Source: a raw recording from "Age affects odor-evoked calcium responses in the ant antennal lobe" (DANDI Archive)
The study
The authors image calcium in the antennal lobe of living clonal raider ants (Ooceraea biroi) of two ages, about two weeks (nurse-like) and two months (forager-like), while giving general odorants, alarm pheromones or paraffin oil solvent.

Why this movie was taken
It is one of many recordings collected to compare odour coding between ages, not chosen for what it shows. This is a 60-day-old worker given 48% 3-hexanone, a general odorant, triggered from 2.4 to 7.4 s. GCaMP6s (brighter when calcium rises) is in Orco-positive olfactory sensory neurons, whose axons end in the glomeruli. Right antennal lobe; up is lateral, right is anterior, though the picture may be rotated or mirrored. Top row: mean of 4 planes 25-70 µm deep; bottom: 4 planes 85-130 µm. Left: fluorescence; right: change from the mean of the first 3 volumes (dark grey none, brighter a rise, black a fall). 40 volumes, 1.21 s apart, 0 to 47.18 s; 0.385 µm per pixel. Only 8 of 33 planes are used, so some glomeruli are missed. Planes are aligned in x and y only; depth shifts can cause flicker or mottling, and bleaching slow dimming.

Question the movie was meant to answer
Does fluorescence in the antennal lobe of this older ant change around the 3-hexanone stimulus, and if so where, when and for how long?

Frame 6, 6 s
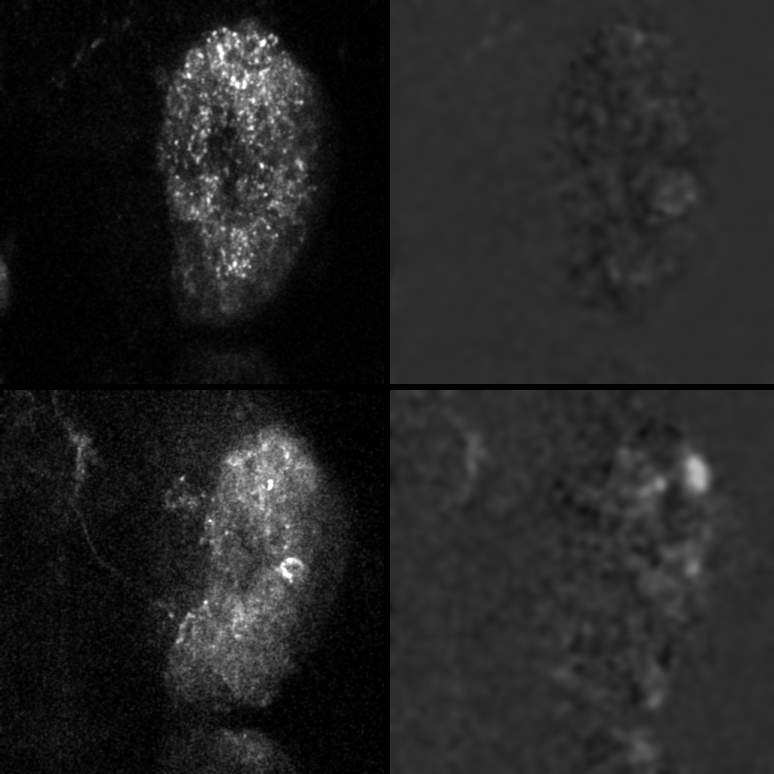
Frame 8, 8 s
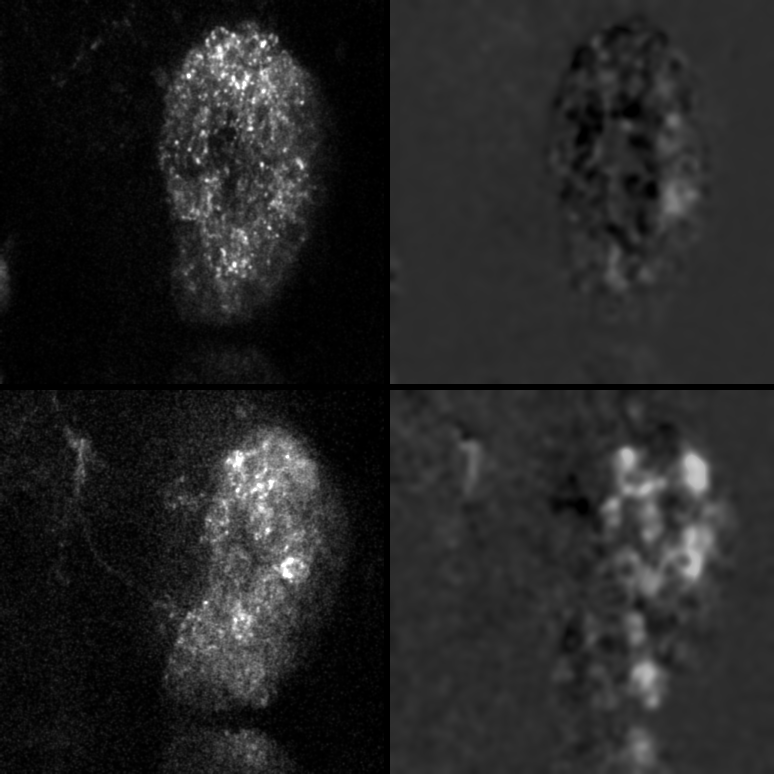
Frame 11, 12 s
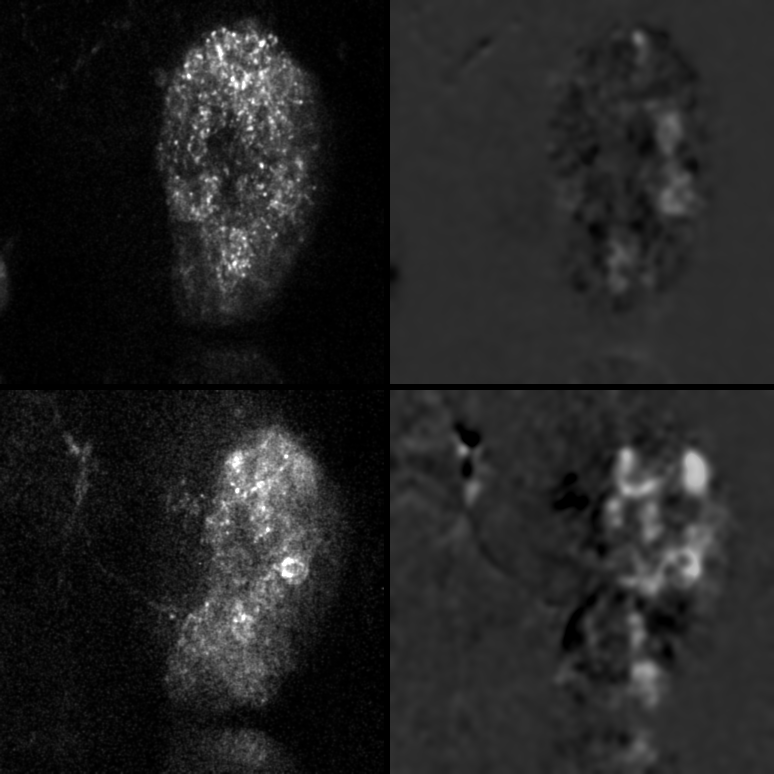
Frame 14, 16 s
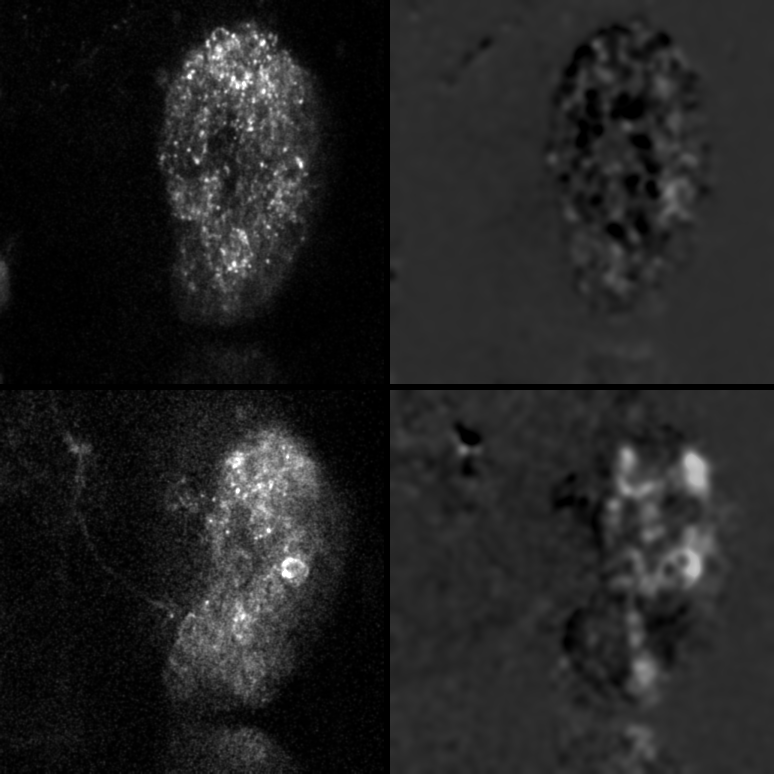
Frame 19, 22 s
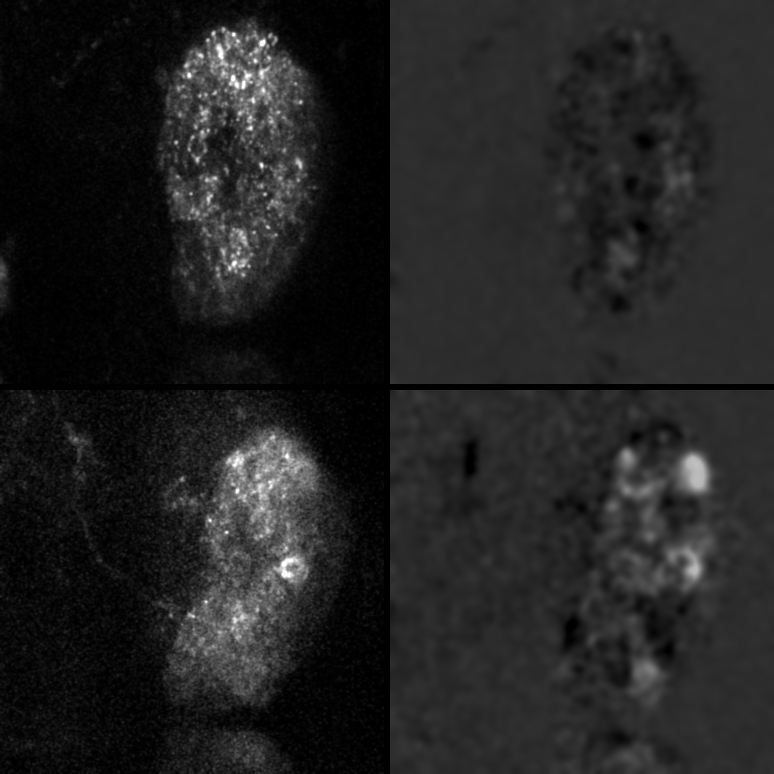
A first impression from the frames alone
Sensory input outlasts the odour at one glomerular site while near-equal neighbours shut down early. Frames: the lateral-anterior site rises first (about 4.8 s), barely falls to 22 s and is still visible at 47 s. Lateral and medial patches nearly match it in the change map at 10 s but lose a third or more of their rise by 12 s, and the across-gap site fades faster still. Established: sites served by the same sensor should share its decay, so GCaMP6s kinetics alone do not predict such different plateaus. Inference: receptor types differ in sensitivity to residual odour, in deactivation or in presynaptic inhibition. The earliest onset together with the longest tail fits the most sensitive receptor still responding to a falling concentration. Differences in sensor level or clipping could exaggerate the contrast.

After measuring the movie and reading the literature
Odour afterglow differs between sites, not uniquely
In an older raider ant smelling 3-hexanone, calcium in two places in the smell centre faded more slowly than in two others, in two of two trials of that ant, but the place that lit up first was never the longest-lasting and a shift in focus made the contrast look sharper.

In this two-month-old ant the sensory axons at a lateral-anterior (LA) site are the first to show calcium after 3-hexanone, and stay raised long after the five-second trigger. LA is up 41% at 4.8 s, earliest of 22 sites, and keeps 81% of its rise at 19-25 s. Its pixels are not clipped.

LA is not, however, a uniquely lasting site: in 0 of 2 trials of this ant does it have the longest retention outright. The ring-shaped site below it rises two seconds later and lasts as long. What repeats, in 2 of 2 trials, is a division into slower sites (LA, ring) and faster ones (medial, gap): 0.81 and 0.77 against 0.48 and 0.26 in this movie, 0.55 and 0.61 against 0.31 and 0.27 in the repeat. The lateral site is intermediate, and after correction equals LA in the repeat. These are two trials of one ant.

The abrupt fall of the neighbours by 12 s is partly an artefact. Between frames 9 and 11 lobe that never responded also dims by 0.12-0.24, and texture similarity is at its lowest. Dividing by non-responding lobe cuts the loss to about 20% at lateral and medial and 43% at gap. Each panel averages four planes, so depth movement can imitate decay; order survives the correction, but the correction is crude.

Mechanism is untested: there was no solvent trial, odour monitor, dose series or receptor block. The idea that the most sensitive site rises first and lasts longest fails the one test available: half-rise time and retention are uncorrelated in four movies (few sites, low power), the ring is late but lasting, and the gap patch early but brief.

I first judged that the LA tail vanished in the repeat. That was an off-centre region and is withdrawn; LA does decay faster there than here.

A lead remains. Under ethylpyrazine a lone lateral-anterior site stays raised to the end in 2 of 2 trials, at 1.4-2.0 in one ant and about 0.45 in this one. In another ant's 3-hexanone trial a roughly corresponding site is the longest of 24, though 7 rise earlier; a third ant shows nothing special. Homology is only positional.

The nearest paper is the source itself: it reports that PGb declines more slowly to 3-hexanone in old than in young ants. LA may or may not be PGb. Prolonged, site-specific responses are known in flies and in carpenter-ant projection neurons. What is left is a modest new case of a known kind.

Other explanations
(1) The most sensitive receptor follows residual odour, so earliest onset goes with longest tail. For: LA is earliest of 22 sites and second in retention. Against: the ring is late and lasts as long; the gap patch is the second of five to rise and fades fastest; no correlation in 4 of 4 movies; ethylpyrazine raises LA only from about 11 s yet persistently. About 12%.
(2) Slow odorant- or receptor-specific termination at particular glomeruli. For: slow and fast groups repeat 2 of 2; the ant-B site retains 0.92; a lone site persists under ethylpyrazine 2 of 2; fly precedent PMC4735300. Against: LA falls faster in the repeat (0.55 against 0.81); few ants. About 30%, as one cause within the best explanation.
(3) Wholly depth shift, bleaching or plane averaging. For: the step at frames 9-12; LA's centroid in the repeat moves about 10 px between frames 7-12 and 17-22. Against: compact rises at odour time; order survives correction in 2 of 2 trials. About 12%.
(4) Sensor saturation or clipping. Against: no clipped LA pixels; the repeat peaks higher (1.47 against 1.28) and falls faster. Under 5%.
(5) LA is PGb, whose slow decay in old ants is already published. For: same odorant, age and readout. Against: LA responds to ethylpyrazine, the focal glomeruli reportedly do not. Location unchecked, figures unavailable. About 20%, compatible with the best explanation.

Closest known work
PMC11265976 (opened), nearest: slow decline of 3-hexanone responses in PGb of old ants. Same species, odorant, age and reporter; compares ages. What is left as new is only a within-trial contrast between unnamed sites in one ant.
PMC5960692 (passages opened): Drosophila ORN axon calcium in glomeruli scored on, off or prolonged. Same phenomenon; fly.
PMC4735300 (passages opened): prolonged tonic responses specific to odorant and receptor (Or42b), mentioning a similar class of pyrazine ligands for other receptors. A candidate mechanism; fly electrophysiology.
PMC4994068 (passages opened): sustained OSN firing after strong odour, sharpened at terminals by presynaptic GABA receptors. Supports an inhibition cause; voltage imaging, fly.
PMC2841603 (passages opened): Camponotus glomeruli show phasic to prolonged tonic time courses; projection neurons, not sensory axons.
The 2023 ant PGb paper was not found in the open collection.

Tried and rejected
My own first reading, that the LA tail vanishes in the repeat (LA 0.43), is withdrawn: that ROI was off-centre. Shifting it gives 0.43-0.63, the peak-centred ROI 0.63, the whole patch 0.55. In the main movie jitter changes little (0.77-0.84).
Measurements against the present reading: corrected lateral equals LA in the repeat (0.70, 0.68); LA itself decays faster in the repeat; other3 shows no special site.
Other rejections: clipping of LA; repeated frames, none seen; residual xy drift under 1 px. Matching ants by image correlation: other2-other5 0.37 in the deep layer against 0.13-0.18 for pairs judged different, so probably one animal, inferred.
Artefact check: averaging four planes 15 um apart can blend glomeruli and turn depth movement into false decay; it can account for part of the 10-12 s drop, less easily for the ordered decay in 2 of 2 trials.

